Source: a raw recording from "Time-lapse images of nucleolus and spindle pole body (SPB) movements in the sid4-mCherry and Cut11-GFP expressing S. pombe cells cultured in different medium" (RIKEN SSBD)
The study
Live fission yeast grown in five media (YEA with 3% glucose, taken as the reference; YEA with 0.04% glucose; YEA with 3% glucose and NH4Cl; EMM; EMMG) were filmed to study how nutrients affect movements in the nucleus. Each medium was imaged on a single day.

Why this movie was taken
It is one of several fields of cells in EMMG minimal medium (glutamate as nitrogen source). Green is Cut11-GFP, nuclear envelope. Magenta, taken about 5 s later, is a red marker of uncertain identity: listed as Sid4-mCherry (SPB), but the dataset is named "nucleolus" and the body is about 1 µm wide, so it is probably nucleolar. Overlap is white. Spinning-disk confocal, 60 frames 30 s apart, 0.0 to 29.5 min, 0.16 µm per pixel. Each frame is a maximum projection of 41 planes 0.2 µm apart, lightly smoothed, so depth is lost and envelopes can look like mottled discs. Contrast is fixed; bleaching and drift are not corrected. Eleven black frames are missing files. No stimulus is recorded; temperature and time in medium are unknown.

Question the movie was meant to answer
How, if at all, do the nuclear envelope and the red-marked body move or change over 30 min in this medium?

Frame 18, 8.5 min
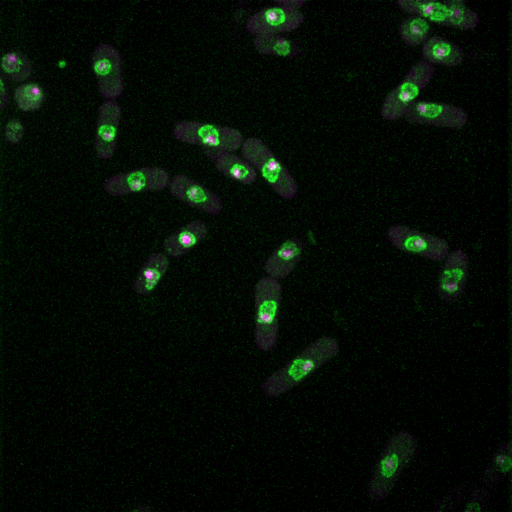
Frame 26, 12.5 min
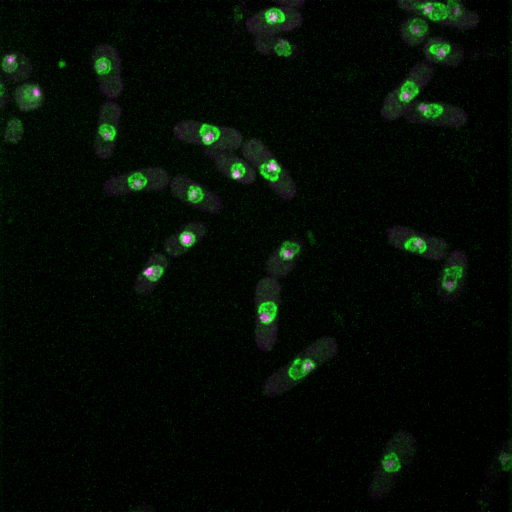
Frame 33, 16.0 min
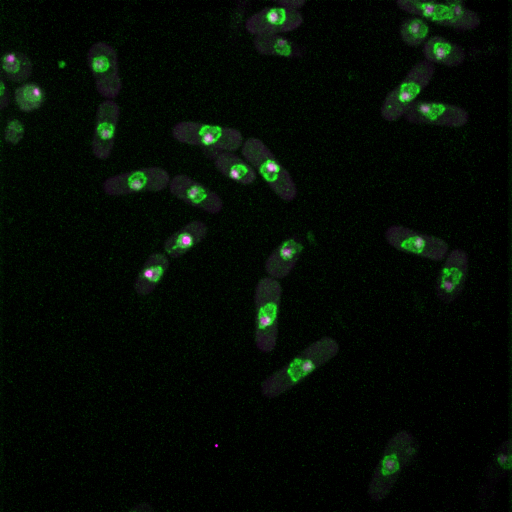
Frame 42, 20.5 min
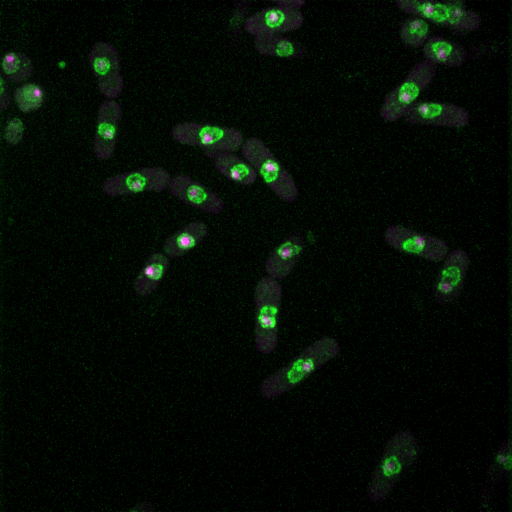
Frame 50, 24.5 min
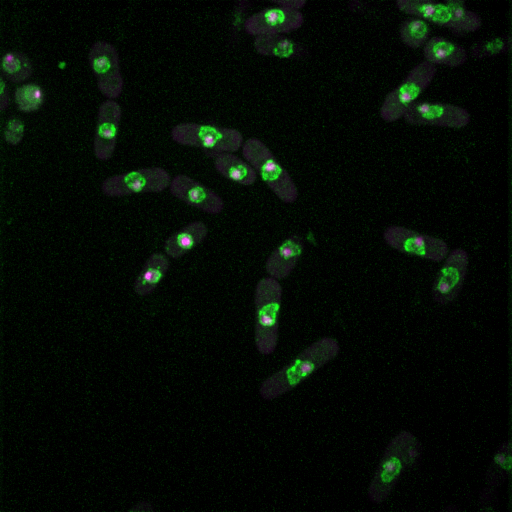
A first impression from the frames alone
Cut11-labelled tail grows from a round interphase nucleus, retracts and leaves a shuttling spot. Seen: the round nucleus becomes pointed at 15.0 min, bears a thin tail at 15.5–16.0 min reaching toward a faint spot that was already there, pulls back by 17.0–17.5 min, and leaves a bright spot that moves out near 18 min, returns by 19.0–19.5 min and is gone at 20.5 min. The red body stays in the round part. Possible explanations: membrane drawn along a microtubule, fusion of a detached pore-bearing fragment with the nucleus, or release of envelope material for turnover. Loss of the spot after its return is compatible with reabsorption, which would be the most novel reading.

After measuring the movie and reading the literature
Yeast nucleus buds out a transient bright spot
In one resting fission yeast cell the nuclear envelope drew out a short tail that gave way to a bright spot beside the nucleus, and within about four minutes the spot was back at the nuclear edge and then gone; whether it was ever cut off cannot be told from these flattened images.

What cannot be tested comes first: these are flattened stacks with no depth, no photobleaching and no tubulin, lumen or Atg8 marker, so continuity and cause are open. The firm result is one event in one cell.

The nucleus of the upper of two short cells in EMMG, nearly round at 13.5-14.5 min, became pointed at 15.0 min, drew a tail toward its neighbour at 15.5-16.0 min, and at 17.0 min had a compact bright spot just off its rim instead. A single spot was back near the rim by 19.0, touched it at 19.5 and was gone at 20.5 min. The spot stands about 40-55 times above background variation and carries about 3-4% of the projected nuclear signal. The red body stayed in the round part. The first reader's description holds, with one caveat. At 18.0 min there are two bright objects: an outer one 2.8 um from the nuclear centre and an inner one at a renewed nuclear point. The inner sits where the spot had been, and the outer lies near the older faint spot's earlier position, so the reported excursion rests on assigning identity across 30 s. The frames at 16.5 and 20.0 min, where the spot formed and may have vanished, are missing.

Reabsorption is possible but not shown. The nucleus brightened by about one spot's worth after the loss, but control nuclei drift by similar amounts and the gain is not sustained in frames 45-46. The gap is slightly brighter than cytoplasm elsewhere, which blur could explain. Projection could fake the touching and the disappearance, though hardly the tail and the separate spot; smoothing would fill a gap, not make one.

I prefer a tether or bud that retracted without full separation (about 50%), over scission and re-fusion (about 10%). Microtubules deform the interphase nucleus elastically (PMC6829894) and fission yeast nuclei form thin tethers (PMC1993828), but force here is inference. Nucleophagy is a serious rival: in starved cells, protrusions release puncta or abort (PMC13201548). In a yep1 mutant, puncta that look separate remain joined through the outer membrane (PMC10659188), a warning against reading a gap as detachment.

None of five other movies showed a full cycle. One, EMMG_field4, showed a tail and then a spot before the film ended. The screen missed that short event and its candidates were only partly inspected, so rarity is not established and nothing is claimed about media.

The record has no paper and I found none. What is left as new is a single apparent leave-and-return sequence within a known class.

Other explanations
1. Nucleophagy as the driver, completed or aborted, about 15% (an aborted bud overlaps the best reading). For: in nitrogen-starved S. pombe, protrusions form, some release cytosolic puncta, others vanish (PMC13201548). Against: EMMG is not recorded as starvation; a released cargo would not be expected to return; no Atg8.
2. True scission, then re-fusion, about 10%. For: separate-looking spot, return, loss near the rim. Against: a hidden neck gives the same pictures; the signal balance is not decisive.
3. Spot moved above or below the nucleus and hidden by projection, or went to a vacuole, about 15%. For: contact at 19.5 min and disappearance are exactly what projection can fake. Against: no reappearance in 9 min; no gradual fading.
4. Interaction, merging or exchange with the older faint spot, or a remnant of the last division, about 8%. For: the faint spot brightens in f31-33 and the outer object at 18.0 min lies near its former position. Against: both are visible together in six frames and the faint one persists afterwards; division remnants occur in 3YEA_field12, but this bead follows a new tail.
5. Noise, debris or splice, about 2%. Against: tail tip plus six frames with a separate spot, coupled to nuclear shape change; unsaturated.

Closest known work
Nearest: PMC13201548 (opened). Wild-type S. pombe after 2 h nitrogen starvation: envelope protrusions (Bqt4); many release a cytosolic punctum, others disappear without one. Same: protrusion, nearby envelope punctum, or retraction. Differs: starvation and other markers; the passages read describe no punctum that leaves and returns. Left as new: only one apparent leave-and-return sequence with Cut11 in EMMG.
PMC10659188 (opened): in starved yep1-deleted cells nucleus-derived puncta that look separate stay continuous through the outer membrane with the envelope/ER (FRAP); separated cargo re-fusing with the ER is proposed as an alternative. Differs: mutant, starvation or DTT.
PMC1993828 (opened): interphase tethers from intranuclear microtubules on ned1 overexpression. Same shape; different cause, no bead or reclaim in the passages read.
PMC6829894 (opened): review; interphase microtubule forces deform the envelope elastically; no tail-to-spot event in the passages read.
PMC7264229, PMC6478680 (abstracts only): envelope-ER boundary and membrane flow, background.

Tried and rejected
Faint spot as the sole origin of the bright one: rejected for most frames, since both coexist; contact between them at 18.0 min not excluded. Bleaching as cause of loss: rejected, spot as bright at 19.0-19.5 as at 17.0. Saturation: at most 0.6% of nuclear pixels, spot none. Line-profile search for a bridge: inconclusive. Nuclear-signal balance: inconclusive, contradicted by f45-46. Sister cell's small spot (156,263): stays 3-5 px from its nucleus, no tail. EMMG_field4 candidate (305,114): a lasting lobe at the red body. First crops in checks were misplaced on the lower cell and not used.

